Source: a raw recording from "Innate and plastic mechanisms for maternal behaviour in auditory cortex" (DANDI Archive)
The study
Isolated mouse pups emit ultrasonic distress calls, and virgin females can learn to retrieve them while co-housed with a mother and litter. The authors imaged calcium in excitatory or inhibitory neurons of female auditory cortex during pure tones, pup calls and tempo-morphed calls, to ask how much call sensitivity is innate and how experience and oxytocin shape it.

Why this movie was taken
It samples inhibitory neurons in a pup-experienced (co-housed) virgin, mouse EV104 (C57BL/6), left auditory cortex, in vivo, while calls with changed inter-syllable intervals were played. The session label contains '71b', listed as a prototypical call; the numbers after it are unexplained. Sound times are not stored. One grey two-photon panel: a cell brightens as calcium rises with firing; the indicator is not named. Raw rate 3.9 frames/s (0.256 s per frame); 228 frames, 0-58.11 s on the clip clock, from raw frames 1639-1872 of 2020. A 7-frame (1.8 s) running mean and 1.3 px smoothing blur fast events; fine flicker is photon noise. Fixed contrast, no motion or bleaching correction, 1.5-fold enlargement; scale unknown, possibly rotated or mirrored.

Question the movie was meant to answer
Do inhibitory neurons change brightness while morphed calls are played, and if so which cells, when and how strongly?

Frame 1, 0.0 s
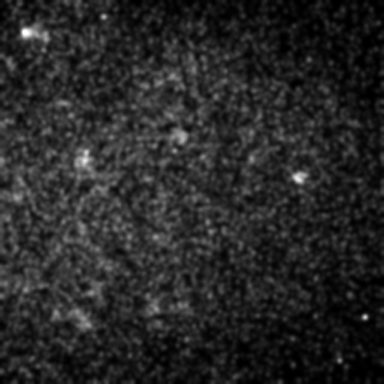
Inhibitory interneurons make up a minority of auditory cortical cells, and they fit this sparse picture: a few compact bright bodies stand apart in a dim, grainy mesh that probably combines their dendrites and axons with out-of-focus signal. In other work, these GABA-releasing cells are driven by thalamic and local excitatory input, and they set how strongly and how precisely in time their excitatory neighbours answer sound. When an interneuron fires, calcium enters through voltage-gated channels and binds the indicator, so its soma brightens within a fraction of a second and fades more slowly. The morphed calls alter the gaps between syllables, testing whether these cells in a pup-experienced female care about call tempo.

At this moment most of the network looks weakly active or simply dim. About four soma-sized spots stand out, the two brightest being compact, while fainter patches may be cells slightly out of focus. One frame cannot separate recent firing from high resting calcium, heavy indicator expression or, for the smallest steady points, autofluorescent granules. A thin, curving strand below one soma may be a dendrite. Because sound times are missing, later brightening will show activity, but not by itself a response to a call.

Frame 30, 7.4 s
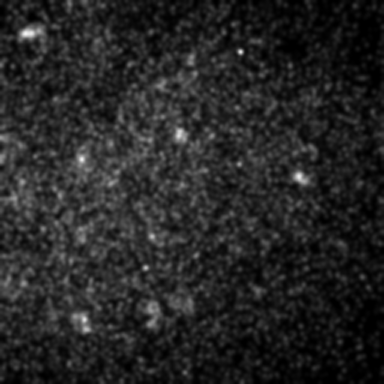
One interneuron near the centre of the field may have fired a brief burst, though the change is not far above photon noise. Its soma is brighter from about 1.3 to 2.6 s than at the start and has largely faded by 3.6-4.9 s. That fits calcium entering during spikes and then being pumped out or buffered, although the running mean hides the true onset and decay. The bright cell to its right does not follow: it falls to about half its brightness near 3.8 s and recovers by 6-7 s. The far-corner cell also dips by roughly a third near 3.5 s, then overshoots its starting level by 5.4 s and eases again. Coincident dips in two distant somata could be a pause in firing, a slight focus shift or chance.

The lower-left soma looks a little brighter around 5-6 s, but by no more than noise would give. The mesh between the cells stays nearly level after the first 2 s. The network therefore shows no common rise, as strong shared sound drive might produce, and without sound times a burst in one cell could be spontaneous. The tiny points I suggested might be autofluorescent granules do not persist, so they are more likely noise.

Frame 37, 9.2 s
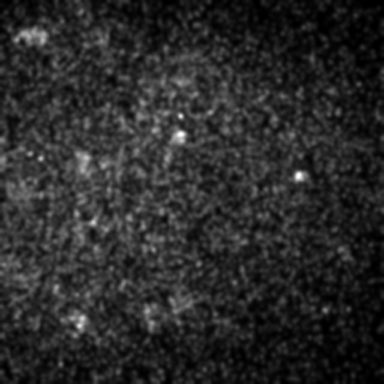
Calcium probably begins to rise across the whole mesh of interneuron dendrites and axons. From about 8.2 s the mesh brightens together in every part of the field, and by 9.2 s it is nearly a tenth above its earlier level. In the striatum, where one interneuron class was labelled, such synchronous mesh signals reported the collective spiking of many cells (PMC6338468), so shared activity is a fair reading here, with out-of-focus cells contributing.

The somata join weakly at most. The central one is somewhat brighter at 8.7-9.2 s, with a short process, perhaps a proximal dendrite, below it, and the right member of the bottom pair is only slightly up. The far-corner cell changes from a compact spot to a wider crescent without losing total signal, and the right-hand soma looks rounder. Such shape changes are no larger than photon noise produces in these dim cells, so they need no tissue movement, although a small axial shift from breathing or a body twitch cannot be excluded. Without sound times the shared rise could follow a call, a movement or a change in arousal.

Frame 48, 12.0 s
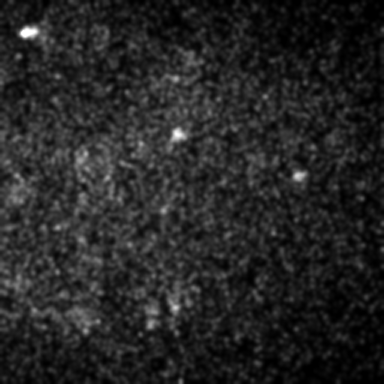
The shared rise in the mesh peaks and clears here, and the right-hand member of the paired cells near the bottom fires most clearly with it. The mesh is brightest near 9.7 s, about 12% above its resting level, and is back down by 12.0 s. The paired soma brightens from 9.7 s, reaches more than twice its earlier signal from about 10.0 to 11.0 s and then fades, while its close neighbour stays level. A burst of calcium entry in one interneuron, recruited by input that also reached many processes, would explain both. The running mean stretches even a single bright raw frame to 1.8 s, so the real event was probably shorter.

The far-corner cell returns from a crescent to a compact, very bright spot by 10.8 s, with a modest gain in total signal. The central soma stays bright, while the right-hand one does not rise and the lower-left cell becomes more diffuse. The outlines vary no more than noise would make them, so a drift of the focal plane is not needed. The activity is therefore common to the mesh but selective among somata, and its trigger remains unknown.

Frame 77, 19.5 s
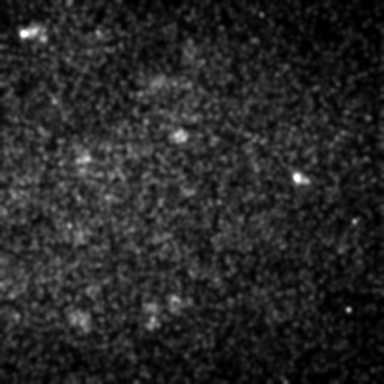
The right-hand interneuron gives the clearest rise of this interval, probably from renewed firing. Its soma fluctuates through 17 s without a lasting gain, then climbs from about 17.7 s to a peak near 18.7 s, about half again its usual signal, and is already easing by 19.5 s. Repeated spiking could keep calcium entering faster than pumps clear it for about a second. The central cell is weakest near 15.5-16 s, brightens with it around 18.4 s and has faded by 19.2 s, so any joint activity is brief, and in the central cell it is barely above noise.

The right-hand soma gains a short extension as it brightens, perhaps the base of a dendrite filling with calcium. The far-corner cell spreads into a second, dimmer lobe and the lower-left cell looks more compact, but neither change of shape exceeds what photon noise gives, so tissue movement is possible rather than shown.

The faint cell left of centre, present since the start, stays near its usual level. The mesh of processes also stays almost flat, in contrast to its rise near 9.7 s. The event is thus confined to one or two cells, and a common call response is not evident.

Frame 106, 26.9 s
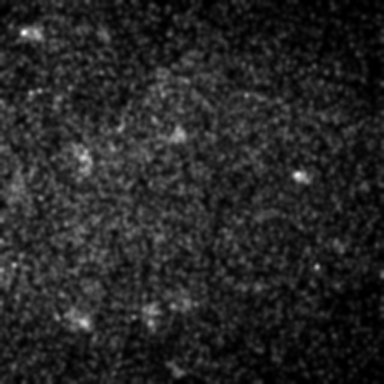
The network is mostly quiet over these seconds, with small changes in separate cells. The right member of the bottom pair brightens modestly around 20.7-22 s and falls back by about 23 s, which could be a short burst, though it is only just above noise. The mesh rises by only a few per cent around 20.5 s and then stays flat, so no strong shared drive is present.

The right-hand interneuron loses its earlier rise by 20.7 s, as expected if firing slackened, then drifts down to its dimmest near 26 s before a small upturn at 26.9 s. The central soma is somewhat brighter at 24-25.5 s and dim again at 26.9 s. The left-of-centre interneuron, visible since the first frame, is briefly lost near 23 s and returns at the same place by 25.6 s. Its swings are of the size photon noise makes, so they do not show that it began firing.

A faint body near the bottom edge is more convincing: it emerges from about 23.5 s and is strongest near 26.6 s, as the far-corner cell fades. Slow calcium build-up could do this, but so could a slight focal shift carrying one body in and another out. No call response can be assigned.

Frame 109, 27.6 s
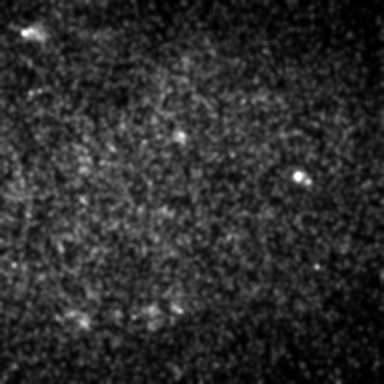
A second shared rise begins, and the right-hand interneuron starts firing more strongly with it. In only 0.7 s the mesh of processes brightens by more than a tenth across the field, as near-synchronous calcium entry into many dendrites and axons would do. The right-hand soma gains nearly half again over the same interval, beyond the change in its surroundings, and a small lobe sharpens beside it, perhaps the base of a dendrite. The common onset suggests that both respond to one input, or that arousal or a body twitch affects them together.

The far-corner cell brightens too, and the right member of the bottom pair gains a compact spot. The central soma looks brighter, but mainly because the mesh around it has brightened. The left-of-centre cell breaks into faint grains and the body near the bottom edge fades. These losses in faint cells leave room for a small focal shift, yet a shift would not readily raise the mesh everywhere at once. The running mean spreads the onset, so its order among cells cannot be read.

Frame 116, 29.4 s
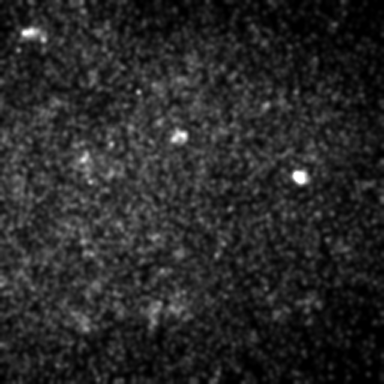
The shared event peaks and clears, but the right-hand interneuron keeps its calcium. The mesh reaches about 18% above rest near 28.7 s and is most of the way back by 29.4 s. The right-hand soma continues to brighten through that peak, fills out until the small lobe beside it merges into one round body, and stays high as the mesh falls. Its firing therefore probably outlasts the shared input, or its calcium clears slowly. The central cell rises by about half between 27.6 and 28.4 s and then holds roughly level, so the two overlap in a raised state.

The right member of the bottom pair also brightens a little at the mesh peak, whereas its neighbour and the lower-left cell do not; the latter fades. The left-of-centre cell re-forms as a faint patch at 29.2-29.4 s, a change within noise. Recruitment among somata is thus uneven, as different interneurons receiving different strengths of input would show, and slight movement could add to it.

The compact spot in the right member of the pair is gone by 29.4 s, about one averaging window after it appeared, so it may have been a single noisy raw frame on top of the weaker rise.

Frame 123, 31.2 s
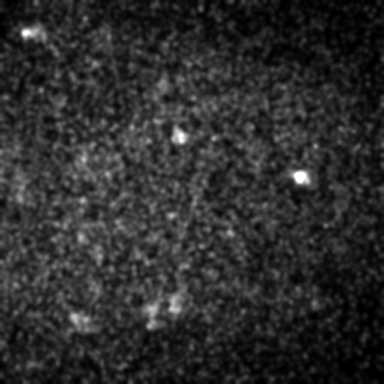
A third shared rise starts about 30.7 s, and several interneurons join it. The mesh is back near rest at 30.0-30.4 s, then climbs by about an eighth by 31.2 s. The right member of the bottom pair, diffuse and dim at 29.4-30.7 s, becomes roughly half as bright again over the last half second, and its left neighbour strengthens too. The simultaneous start in mesh and cells fits renewed common input better than separate cells moving back into focus.

The right-hand interneuron dips slightly between the two events and climbs again at 31.2 s. Its high level between them suggests continued firing or calcium that clears slowly from its soma, so that a second burst adds to what remains of the first.

The central soma changes little and the lower-left cell becomes only slightly more distinct, while the left-of-centre cell dissolves again. Thin strands show briefly to the right of the pair and then above its right member, possibly dendrites filling with calcium or chance alignments of noise. With no sound times, the new event cannot be tied to a call.

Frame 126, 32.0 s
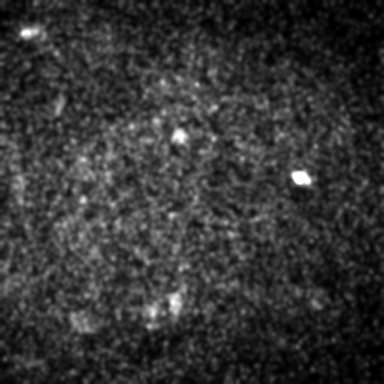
Shared activity builds strongly here. The mesh of interneuron processes climbs to about 30% above its resting level by 32.0 s, rising together across the whole field, as calcium entering many dendrites and axons at once would do. The right member of the bottom pair brightens further into a compact, bright body, its left neighbour is clearer too, and the central soma rises slightly and looks rounder.

The right-hand interneuron broadens into an elongated, uniformly bright body by 31.5 s, absorbing the side lobe. It now exceeds its level in the previous shared event, so calcium is probably being added to what it had kept. Near the top of the display range part of this rise is hidden, and the broader outline may simply be the dim margins of the cell becoming bright enough to show.

The lower-left soma spreads and does not join. A short rod, perhaps a neurite segment, emerges below the far-corner cell from 31.7 s. This is a common response of the mesh with selective recruitment of somata. Whether a call, a movement or a spontaneous change in cortical state set it off cannot be told.

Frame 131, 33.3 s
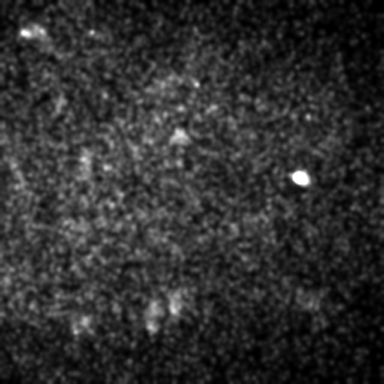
The third shared event peaks and begins to subside. The mesh is brightest at about 32.3-32.8 s, nearly a third above rest, and has lost around two-fifths of that gain by 33.3 s. The central soma fades from a bright, round body to a dim triangle after 32.5 s, and the right member of the bottom pair softens slightly, as calcium clears when common input ends.

The right-hand cell reaches its highest level yet near 32.7 s, at least two and a half times its signal before 27 s, since its core is at the display ceiling. It rose in steps with the last two shared events and fell little between them, so a combination of repeated input and slow clearance, or firing that persists, explains it better than focus. No other soma shows a comparable sustained rise.

The left-of-centre cell re-forms as an elongated patch and the far-corner cell's second lobe re-emerges. Both are too close to noise to identify a returning focal plane. The event is shared by mesh and several somata, but its link to calls remains unknown.

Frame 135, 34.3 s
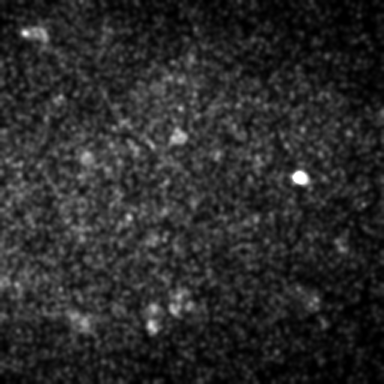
The network is clearing calcium after the shared event. The mesh falls further, to within about a tenth of its resting level by 34.3 s, the right member of the bottom pair loses about a quarter of its signal, and the right-hand interneuron begins to decline. That cell's core is still at the display ceiling, but the saturated area shrinks and its whole-soma signal drops by about 15%, so its calcium is no longer being added as fast as it is removed.

A faint body below the right-hand soma appears from about 33.8 s, just as the others fall. It may be another interneuron whose firing starts later, or a cell brought slightly into focus.

Short, oblique segments sharpen beside the central soma from 33.5 s and a faint strand runs toward them by 34.0 s, probably parts of neurites, although noise can align by chance. The left member of the bottom pair resolves into two spots, perhaps two cells or a soma with a dendrite base. The left-of-centre cell looks smaller and rounder, a change within noise. No new shared rise appears.

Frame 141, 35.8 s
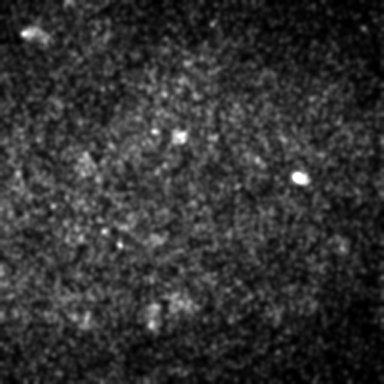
A fourth shared rise is starting. The mesh stays low until about 35.3 s, then brightens by a tenth in half a second to 35.8 s, in every part of the field. The central interneuron becomes brighter and more compact from about 34.8 s and is still rising, as calcium entry during spiking could produce, while the right member of the bottom pair is still diffuse and has only begun to recover.

The right-hand soma remains at the display ceiling and changes little, so modest firing there cannot be followed. The faint body below it, which emerged after 33.8 s, persists, which makes it more likely to be a real cell than a run of noise. A thin strand, perhaps a dendrite, shows near the right-hand soma until about 35.1 s and is then lost.

The left-of-centre cell changes from a small round body to a broader, grainier patch, but by no more than noise allows. Tiny points appear abruptly at 34.8-35.1 s, one near the central soma and two farther below, and remain fixed. Active varicosities are possible, but single noisy raw frames, prolonged by averaging, would look the same.

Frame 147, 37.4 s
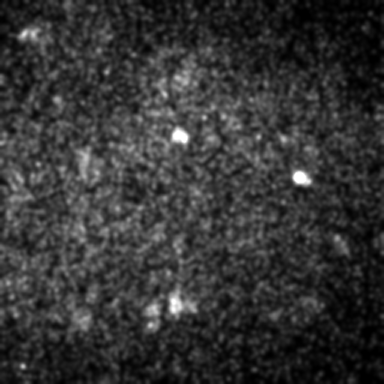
The central interneuron and the right member of the bottom pair raise their calcium together with the mesh, making this the clearest shared event so far. The mesh peaks at about 36.4-36.9 s, a third above rest, and is still high at 37.4 s. The central soma brightens mainly between 36.1 and 36.9 s, nears the display ceiling and holds; the paired cell builds from a diffuse patch to a compact body, nearly doubling its signal. Its left neighbour also peaks briefly near 36.5 s. Common excitatory or neuromodulatory input could drive all of them.

Movement explains this less well, since mesh and several somata rise together without sideways shift, although a small axial change could add to it. The far-corner cell dims and breaks up and the lower-left cell does not join, so recruitment is selective. The right-hand soma rises a little at most, but it is at the display ceiling, so a larger response would be hidden.

The faint body below the right-hand cell stays bright. The tiny points seen at 35.8 s vanish by 36.9 s, after about one averaging window, which favours noise over active varicosities.

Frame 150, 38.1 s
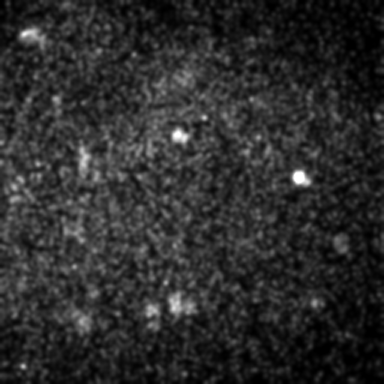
The central interneuron, the right member of the bottom pair and the mesh lose signal together, as calcium clearing after a brief shared event would produce. The mesh loses about half of its gain within 0.7 s. The central soma falls most clearly after 37.9 s, leaving a bright lobe beside a dimmer one, while the paired cell fades more gradually and stays well above its resting level. Their common fall matches their common rise near 36.5 s and supports shared input, though it does not identify the source.

The right-hand soma's side lobe dims and its saturated core shrinks slightly, so its calcium may also be easing. The far-corner cell re-forms from fragments into a brighter crescent, and the faint body below the right-hand soma changes from an elongated patch to a round one. Shape changes of this size occur from photon noise in cells this dim, so tissue movement is possible but not needed.

Because the brightening in the two somata exceeds that of the mesh immediately around them, background haze alone does not account for it.

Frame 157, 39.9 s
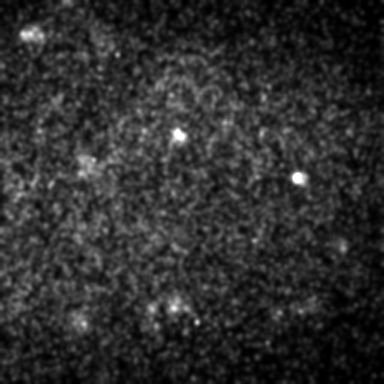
A fifth shared rise follows, and the central interneuron probably fires with it, this time without the bottom pair. The mesh dips until about 38.4 s, then climbs to about 17% above rest by 39.4 s and stays there to 39.9 s. The central soma fades until about 38.7 s, then becomes a single compact body near the display ceiling by 39.4 s and holds. Calcium entering during a short burst could produce such a rise, with the running mean stretching the plateau. The pair's right member stays soft and slips lower, so the coupling between these two cells seen near 37 s is not fixed.

The right-hand interneuron does not rise again. Its saturated core goes on shrinking through this event, so its calcium is now falling even though the mesh is active, which could mean adaptation, weaker drive or inhibition from other interneurons.

A faint process, perhaps a dendrite, emerges beneath the central soma, where calcium spreading during spikes would appear. The left-of-centre cell and the far-corner crescent broaden, within what noise can produce. The mesh and the central soma change in step, which favours shared activity over a focal shift.

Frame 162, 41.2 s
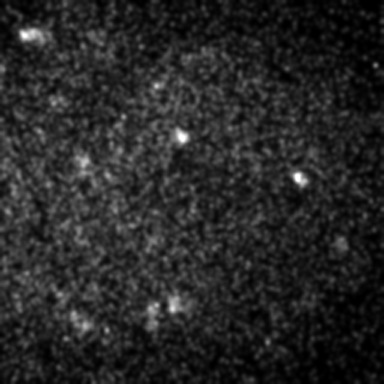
The run of shared events ends here. The mesh holds until about 40.4 s and then falls back to its resting level by 41.2 s, as calcium clears from many processes when common input stops. The central soma peaks with the end of that plateau, near 40.5 s, then narrows to a smaller, tapered body while remaining bright. Its calcium may clear slowly, or it may go on firing for a time.

The right-hand interneuron falls clearly: it shrinks from a round body to a slimmer oblique one with a dimmer lower lobe, and little of it is still at the display ceiling by 41.2 s. Firing has probably eased, since the loss is larger than the fall of the mesh around it. The right member of the bottom pair keeps its raised signal and the faint body below the right-hand cell is still present, so the somata do not all follow the mesh.

The lower-left soma stretches into an oblique patch and the far-corner cell gains a dim tail, changes that noise can give. The common decline therefore reads best as a network quietening at different speeds in different cells.

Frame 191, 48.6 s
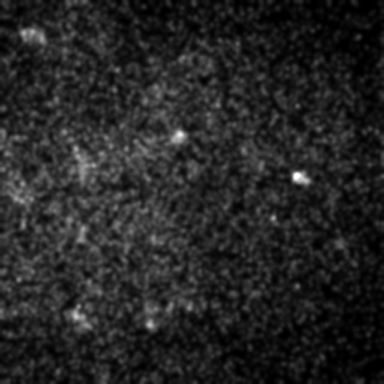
The right member of the bottom pair returns to its resting brightness, probably because its firing ends with the run of shared events. It fades from 41.2 s to a barely visible patch by 45.1 s, the same level it had in the first seven seconds, so it need not have left the focal plane. Its left neighbour strengthens briefly to 43.8 s before weakening. The faint body below the right-hand cell also disappears by about 42 s, and the mesh stays at rest throughout.

The right-hand interneuron has dropped clearly below the display ceiling at 42.5 s, is lowest near 44 s, then brightens again and looks more elongated by 47.4-48.6 s, to about half again its low point. A pause followed by modest renewed firing would fit. The central soma holds until about 44 s, weakens to its dimmest near 47 s and has begun to recover by 48.4 s, so the two do not move together.

The far-corner cell thins to a dim crescent, the one change that leans toward slow drift or a fall in its own calcium. The left-of-centre cell comes and goes within noise. With the mesh flat, these are changes in single cells, and no common call response can be identified.

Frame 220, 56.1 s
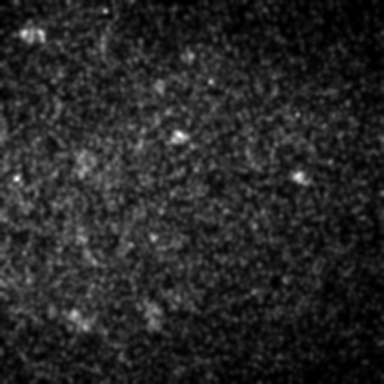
The right-hand interneuron probably reduces its firing, while the central one may become more active. The right-hand soma dims and shrinks gradually from 48.6 s to its low near 53.8 s, at about two-fifths of its starting signal, then partly recovers by 56.1 s. A fall lasting about 5 s suits tapering spikes better than calcium clearing after one short burst. The central soma brightens from about 52 s, is strongest near 53.8 s and then eases. Opposite changes argue against one strong drive shared by both cells, although the central rise is only modestly above noise.

The mesh stays within a few per cent of rest, so no shared event like the earlier ones occurs. The bottom pair's right member remains at its resting level, as expected in such a quiet period. The patch near the field edge condenses into a soma-sized body at about 53-54 s and fades by 56.1 s, so it may be a real cell that was briefly active or briefly in focus.

The far-corner cell breaks into several lobes and the left-of-centre cell changes from streak to patch. Slight drift could do this, but so could photon noise in dim cells. No common call response appears.

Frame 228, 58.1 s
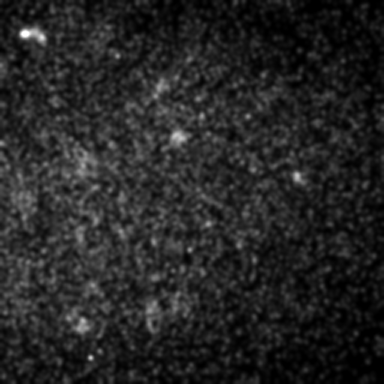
The network ends quietly, with only small changes in single cells. The right-hand soma weakens again, losing about a third of its signal, as slackening fire would produce. The central interneuron is dimmest near 57 s and partly recovers by 57.6 s; this swing is no larger than photon noise gives, so it does not establish a change in firing. The mesh of processes stays at its resting level.

The far-corner cell's lobes merge into one very bright spot with a dimmer tail from 56.8 s, with a small gain in total signal that could come from calcium, noise or a slight change in focus. Near the field edge a grainy, soma-sized patch is still faintly present, but it no longer stands out as it did near 53-54 s.

The left member of the bottom pair now looks like a hollow ring, perhaps a slice through a nucleus that excludes the indicator, though noise could mimic this. An oblique strand above the central soma, possibly a dendrite, also lengthens.

The clip therefore ends with the mesh and the cells that joined its earlier shared rises all near rest, and with no call response that can be assigned.

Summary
Auditory cortical inhibitory interneurons turn excitatory input into GABA release, which limits and times their neighbours' firing. Calcium entering during spikes brightens their somata and processes. Here the main event is a series of shared rises in the mesh of dendrites and axons, joined by some somata and not others.

The mesh brightened across the whole field near 9.7 s (about 12%), 28.6 s (18%), 32.5 s (32%), 36.6 s (33%) and 39.8 s (17%), returning to rest by about 41.2 s. The right-hand cell rose with the second and third events, from modest at 26.9 s to the display ceiling near 32-33 s, at least two and a half-fold, then declined to 42-44 s. It recovered partly by 48 s and was dim at 58.1 s. The bottom pair's right member rose with the mesh near 10, 32 and 37 s and was back at its starting level by 45 s. The central cell was brightest near 37 and 40 s.

Slow focal drift is possible but not shown. Sideways movement stayed below a pixel, and the somata changed shape about as much as photon noise predicts. The left-of-centre and lower-left cells never changed clearly beyond noise.

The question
This movie answers the question partly. Inhibitory neurons did change brightness, together as well as singly, but a response to morphed calls cannot be shown without sound times.

The strongest single cell is the right-hand one: compare 26.9 s with 33.3 s, then 58.1 s. Its peak is clipped by the display, so its true size is hidden. The strongest shared change is in the mesh: compare 26.4 s with 32.0 and 36.4 s, then 43.0 s. The bottom pair's right member roughly tripled between 26.9 and 37.4 s, and the central cell about doubled.

The shared rises might be call responses, but arousal, small body movements or spontaneous network events would look the same. Similar background rises occur in other recordings, including one from a pup-naive female, so they are not by themselves a sign of maternal experience.

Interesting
1. Four mesh events came 3-4 s apart between 28 and 40 s. In the striatum, mesh signals from one labelled interneuron class reported collective spiking (PMC6338468), and in visual cortex the mesh was more reliable and more coherent across the field than single cells (PMC5519560). Calls could have triggered them. So could brief twitches with arousal, which occur spontaneously or after sounds and engage some auditory cortical neurons (PMC13326863). I am confident that the rises are field-wide, unsure of their cause. Sound times, face video and a calcium-insensitive marker would separate these.

2. The right-hand interneuron climbed in steps with two events, stayed high between them, then declined through the later ones. Repeated bursts with slow clearance, persistent firing or later adaptation could each do this. Confidence that its signal rose is high, and low for the cause. Cell-attached recording during imaging, with an unclipped display range, would decide.

3. A faint body below the right-hand cell was present only from about 34 to 42 s, during the later events. It may be an interneuron recruited late, or a cell briefly brought into focus. Confidence is low. Volumetric imaging over many trials, then staining for parvalbumin, somatostatin and VIP, would show whether the cells that join belong to one class.

